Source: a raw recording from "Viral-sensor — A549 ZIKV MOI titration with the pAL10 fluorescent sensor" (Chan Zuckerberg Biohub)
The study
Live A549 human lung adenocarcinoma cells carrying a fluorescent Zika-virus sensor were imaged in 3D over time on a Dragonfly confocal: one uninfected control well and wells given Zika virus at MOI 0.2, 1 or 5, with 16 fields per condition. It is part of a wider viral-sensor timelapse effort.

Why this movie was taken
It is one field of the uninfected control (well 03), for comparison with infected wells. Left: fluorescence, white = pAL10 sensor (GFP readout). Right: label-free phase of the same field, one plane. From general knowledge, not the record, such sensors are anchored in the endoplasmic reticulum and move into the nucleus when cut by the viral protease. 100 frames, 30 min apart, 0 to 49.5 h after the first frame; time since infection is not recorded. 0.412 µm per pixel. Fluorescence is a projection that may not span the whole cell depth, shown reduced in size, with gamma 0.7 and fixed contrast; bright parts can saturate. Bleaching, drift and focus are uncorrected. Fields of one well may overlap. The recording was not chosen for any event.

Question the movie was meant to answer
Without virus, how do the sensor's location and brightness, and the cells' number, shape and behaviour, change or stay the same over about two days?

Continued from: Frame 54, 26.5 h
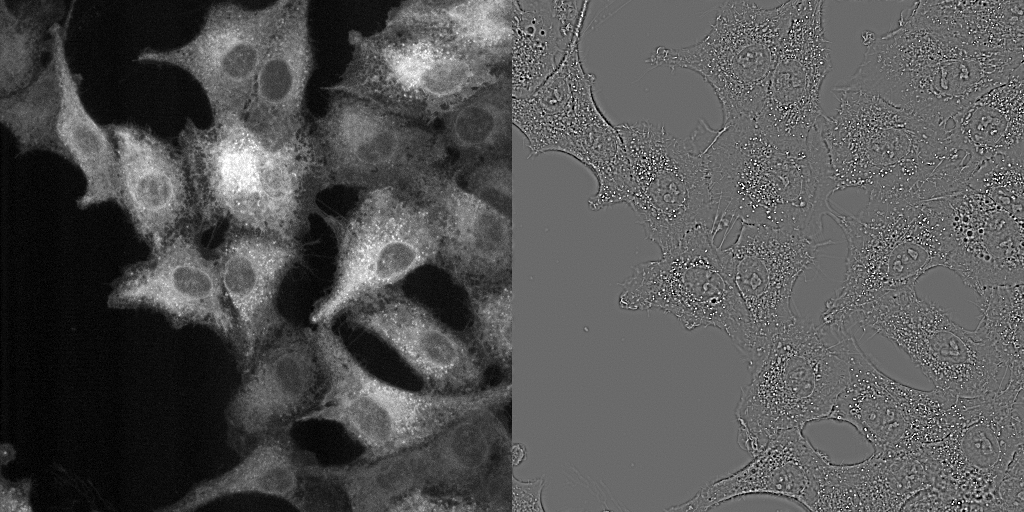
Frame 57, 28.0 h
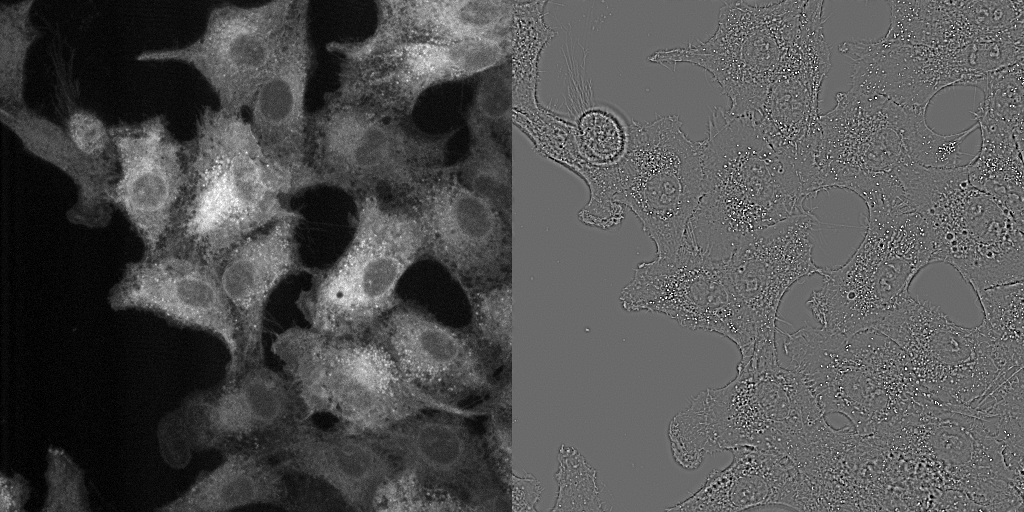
An upper-left spindle cell rounds up abruptly, probably entering mitosis after a long stretch without a clear division. It is still elongated with a visible nucleus at 27.5 h; by 28.0 h it is a compact, refractile ball in phase, with long retraction fibres where its upper arm had been and no clear nuclear rim. No daughters are visible yet, so simple loss of adhesion remains possible. The dim cell beside it stays spread and shows a ruffled tip.

The punctate cell's tapering end, read earlier as a probable trailing tail, becomes active: a thin ruffle appears beside it at 27.5 h, and the end is broad by 28.0 h, suggesting renewed actin-driven protrusion. The bright cell below also spreads, and the long gap between it and its right-hand neighbour closes progressively. The dim cell below the left-hand daughters extends a broad lobe by 28.0 h.

In the spread cells, nuclei stay dimmer than the surrounding ER. The central cell's dense ER shifts below its nucleus, again without nuclear filling.

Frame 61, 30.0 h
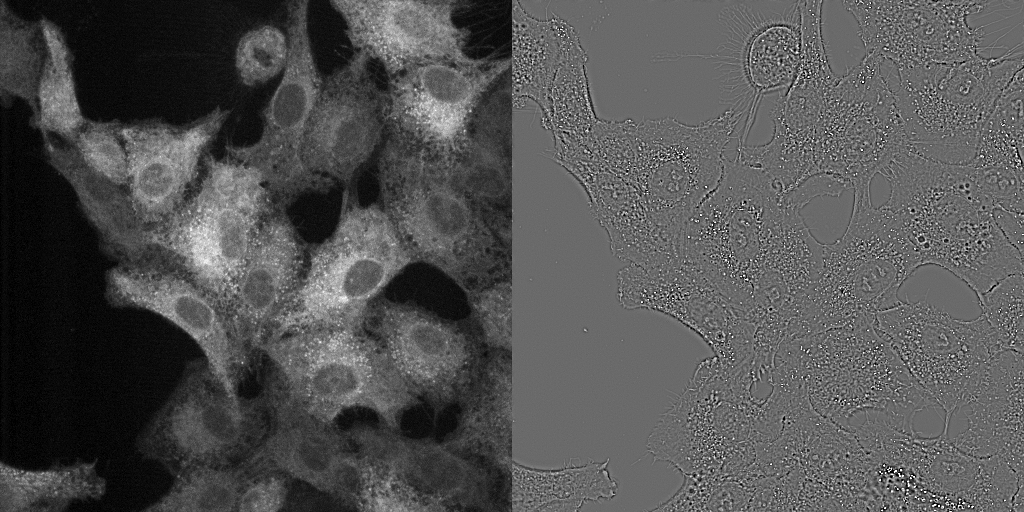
Two uninfected cells pass through mitosis while the sensor stays ER-associated. The upper-left cell that rounded at 28.0 h is two small, touching cells by 28.5 h, so rounding was mitotic, not loss of adhesion. Its daughters elongate from 29.0 h, the upper one probably along retraction fibres left by the mother. By 30.0 h the lower daughter has a nuclear outline again, consistent with envelope and ER rebuilding.

The upper paired cell with the pointed process draws in, widening the gap beneath it. At 29.5 h dark patches interrupt its nuclear region, perhaps condensing chromatin; by 30.0 h it is a refractile ball on radiating fibres, with a dark central gap that probably marks aligned chromosomes. No daughters are visible yet.

The punctate cell's reactivated end closes the gap to its left neighbour by 29.5 h, and the upper-right bright cell spreads meshlike ER into bare space. The bright cell below regains a clear, dim nucleus as its ER shifts, arguing against cleavage.

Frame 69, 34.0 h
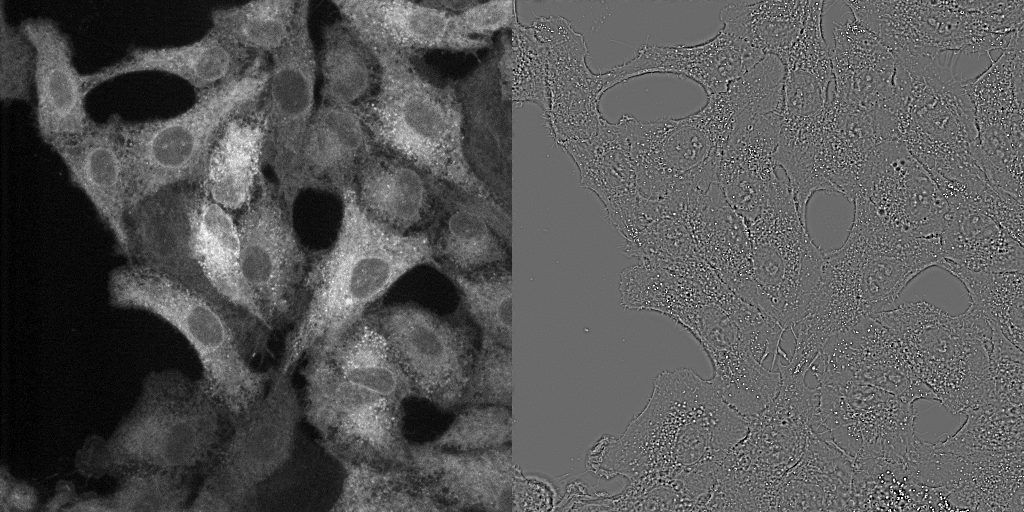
The uninfected cells pass through a burst of mitoses: six divide within about three hours, and their daughters rebuild ER-bounded nuclei. The upper rounded cell cleaves by about 30.5 h, confirming the suspected mitosis. The cell below the triangular bright one is a pair by 31.0 h; the dim cell beside the upper spindle and the upper-right bright cell are pairs by 31.5 h. The central cell and its vacuolated right-hand neighbour follow by 32.5 h, when a cell at the right edge also rounds. Two lineages can be followed: the central cell, born at 9.0 h, divides about 23.5 h later, and the cell below the triangular one, born at 6.5 h, about 24.5 h later. So part of the burst is the next round of division by the earlier daughters.

In the central cell, an interrupted nuclear outline at 31.5 h gives way by 32.0 h to very bright patches around a dark core, probably stacked ER displaced from chromosomes or spindle; the cell below the triangular one shows them at 30.5 h. In other cells the spindle lies in a membrane-free zone with ER densely packed outside it [PMC9066052]. The patches vanish as daughters form; nuclear rims return by 33.5 h, arguing against cleavage.

Rounding enlarges the central gap, then re-spreading shrinks it to an oval. One upper daughter's process reaches the upper-left cell by 33.5 h, enclosing bare substrate.

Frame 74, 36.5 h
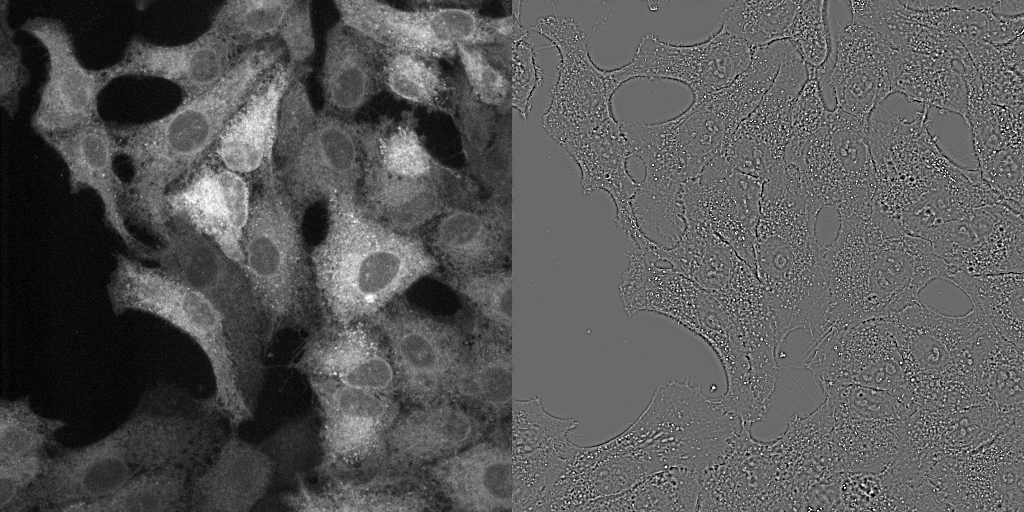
Two more cells divide, and the sensor again passes through a brief mitotic rearrangement. A bright upper-right cell is spread with a rimmed nucleus at 35.0 h. By 35.5 h it has drawn in around a dark core, with intensely bright curved patches at its edge, probably stacked ER pushed away from chromosomes and spindle. By 36.0 h two daughters have moved apart across retraction fibres and the patches are gone. The upper daughter has a nuclear rim by 36.5 h; the lower remains a compact bright mass whose nucleus is unresolved. This cell was already spread next to the other upper-right cell while that one was in mitosis at 31.0 h, so it is not one of its daughters. The dim upper spindle cell, its nucleus clear and oval at 34.5 h, draws into a narrow column without a distinct nucleus by 36.0 h and is two compact bodies by 36.5 h, so it probably divided too.

The triangular cell withdraws its lower tail by 35.0 h and broadens as the central gap narrows, while bare substrate opens below. A bright spot beside its dim nucleus, glimpsed at 32.5 h, becomes steady from about 35.5 h, perhaps compacted ER. The lower bright central daughter spreads leftward, its nucleus still rimmed.

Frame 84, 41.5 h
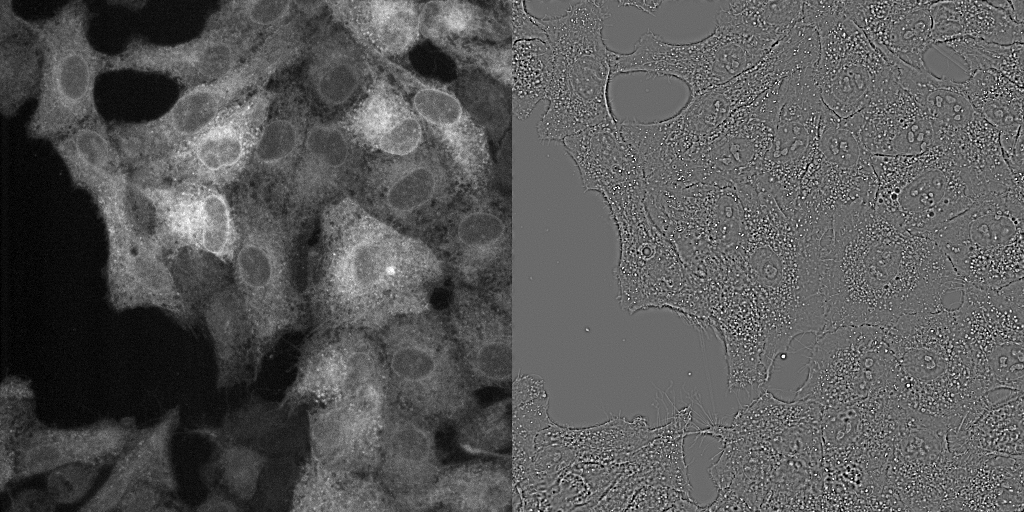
The uninfected cells divide further and tighten the monolayer, without lasting nuclear filling by the sensor. The dim cell below the bright left-hand pair pulls back from its neighbours by 39.0 h, opening small gaps, and is two refractile, rounded daughters by 40.0 h. These look almost uniform, probably because their compact shape hides the ER mesh and re-forming nuclei; by 41.5 h they have re-spread. Near the lower field edge another dim cell rounds around a dark core at 39.5 h and is two compact bodies at 40.0 h. At the right edge a cell draws in at 41.5 h with a bright curved patch, probably also in mitosis. The upper-right daughter that was a bright mass at 36.5 h shows a rimmed nucleus by 37.5 h, supporting mitotic geometry over cleavage.

In the dim cells above the triangular cell, nuclei blur at 37.5-38.5 h and two rimmed nuclei lie side by side by 39.0 h. Division of one cell is unlikely: one nucleus belongs to the lower probable daughter of the upper spindle cell, which has spread down against its dim neighbour.

The triangular cell and its neighbour narrow and largely cover the gap between them. Its bright spot moves around the nucleus, whose rim blurs by 41.5 h, probably under ER. Lower down, retreating cells open bare substrate, leaving fine fibres.

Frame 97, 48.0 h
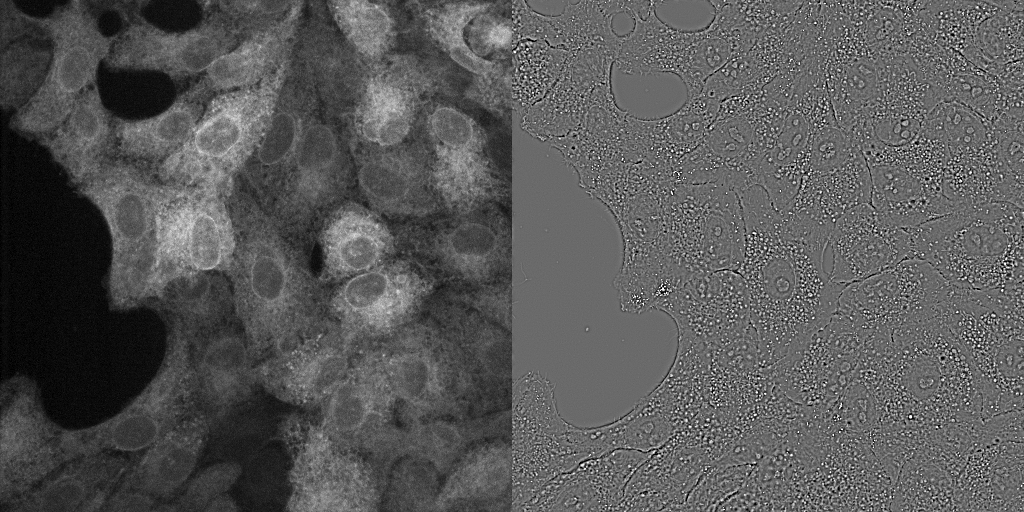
The triangular cell divides, and its daughters rebuild ER-bounded nuclei without lasting nuclear filling by the sensor. Its nucleus is clear and dim again from 42.5 h, supporting overlying ER as the cause of the earlier blur, and its bright spot fades by 45.0 h, before rounding, so this accumulation was reversible. By 46.0 h the cell has drawn in on retraction fibres around a dark, irregular core, where condensed chromosomes and spindle probably exclude ER. It pinches in two at 46.5 h; two compact daughters lie there by 47.0 h, and sharp nuclear rims are back by 48.0 h. Their contraction opens a gap beside them that narrows to a slit as they re-spread.

Beside the upper oval gap, a cell narrows at 45.0 h with a bright beaded tail and loses its nuclear outline, and two small cells replace it by 45.5 h, so it divided too. It is the upper daughter of the left-hand cell, born at 15.0 h, about 30 h earlier; the triangular cell was born at 10.0 h, about 36 h earlier. Both are slower than the 23-25 h of the two cells followed before, so cycle length varies widely here.

Lower down, the dim cells spread and join the lower group, closing the small gaps by 45.0 h and reducing the large bare area. At the upper right edge, a bright compact body sits within a dark crescent, possibly a rounded cell or cell-in-cell structure.

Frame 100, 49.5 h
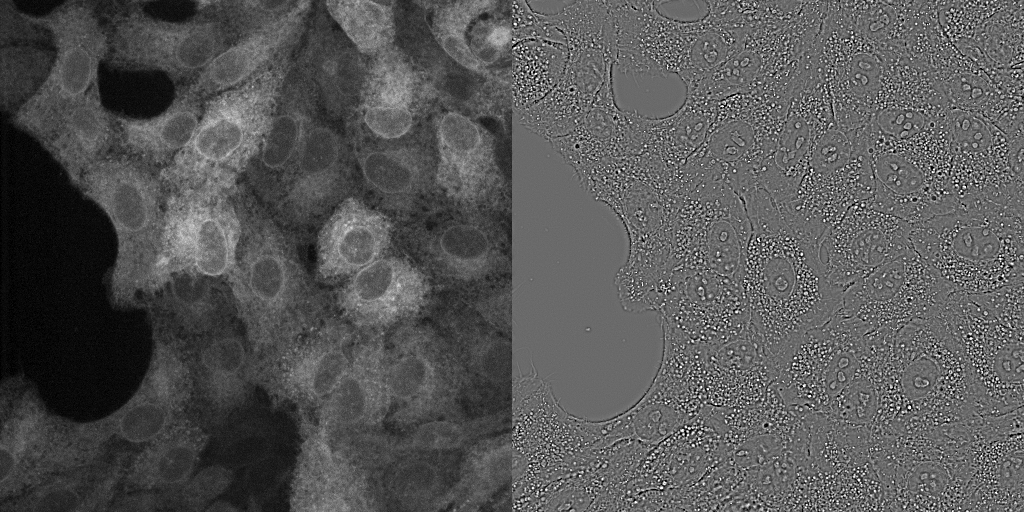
The newest daughters settle into interphase, and the uninfected layer ends the recording nearly confluent with its sensor still ER-associated. The triangular cell's two daughters flatten a little; their nuclei stay rimmed and dimmer than the cytoplasm, and the slit beside them shrinks. Bright marks inside the upper daughter's nucleus at 48.5 h are probably folds of nuclear envelope. A small ring beside the lower daughter's nucleus could be a micronucleus or an ER-wrapped vesicle.

In the upper-right bright cell, a puckered nuclear outline becomes a smooth cap by 48.5 h, while dense ER stays on one side. Cells close the small round gap at upper left by 48.5 h and edge into the large bare area, probably by lamellipodial spreading. No clear division occurs.

From about a dozen cells, division and some migration have filled most of the field. Without virus, nuclear regions brightened only transiently, around mitosis, compaction or ER rearrangement; infected wells would need to show persistent nuclear filling in spread cells to indicate cleavage.

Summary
A549 cells crawl, exchange contacts and divide while the pAL10 sensor follows their ER. At 0 h about a dozen attached cells show meshlike cytoplasmic signal, nuclear rims and dimmer nuclear interiors. They repeatedly pull in protrusions, leave retraction fibres and spread again. Mitosis is seen from 6.0 h: the rim disappears, dark gaps probably mark chromosomes or spindle, and the cell splits by 6.5 h. The same sequence is clearer at 8.0-9.0 h, with rims back by 10.0 h. Other divisions follow to 11.0 h and at 14.5-15.0 h. After a long stretch dominated by migration and ER rearrangement, divisions resume at 28.5 h, six cells divide between about 30.5 and 32.5 h, and more divide at about 36, 40 and 45-47 h. By 49.5 h, division and some migration have produced a nearly continuous layer around one large bare area. The newest daughters again have rimmed, dim nuclei.

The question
The movie answers clearly for location and behaviour, less so for brightness. Without virus, the sensor stays ER-associated, and no spread cell shows lasting nuclear filling (0, 11.5, 22.0, 30.0 and 49.5 h). Nuclear regions brighten or blur briefly during mitosis, compaction or ER gathering, then recover (8.5-10.0, 23.0-24.0, 46.0-48.0 h). This is a meaningful negative: in one MOI 5 field of the same experiment, evenly filled nuclei in spread cells become common from about 17.5 h. Cells increase from about a dozen to at least 30 visible nuclei and from about a third to about four fifths of the field, changing from isolated spindles to broader, crowded cells. Brightness differs strongly between cells throughout. Mean sensor signal over cell-covered area falls by roughly 40%, and by about 30-35% in two other fields of this well, but bleaching, thickness, expression and immigration cannot be separated.

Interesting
Divisions cluster at 6.5-11 h and 28.5-32.5 h, suggesting partial cell-cycle synchrony, perhaps from plating. Two followed cells took about 23.5 and 24.5 h between divisions, but two others took about 30 and 36 h, so any synchrony decays quickly. Confidence is low: few cells were followed. Tracking all 16 fields with a FUCCI reporter, against cells plated at different times, would test this.

Before some divisions the sensor forms intense curved patches around a dark core (30.5, 32.0, 35.5 h) that vanish in the daughters. They could be stacked mitotic ER, which packs around the spindle's membrane-free zone in other cells [PMC9066052], or sensor-induced membrane stacking. The rearrangement is clear; its structure is uncertain. A second ER marker, a chromatin dye, low-expressing cells and electron microscopy would separate these.

Refractile granules look denser in phase at the end, but within cell-covered area they stay roughly level to about 40 h and rise only modestly and unevenly in the last hours, so most of the change is greater cell cover, with focus a possible contributor. A few cells carry large vacuoles from as early as 3.5 h, perhaps swollen endolysosomes. Granule identity is a guess; BODIPY and LysoTracker staining across densities, with and without illumination, would test this.

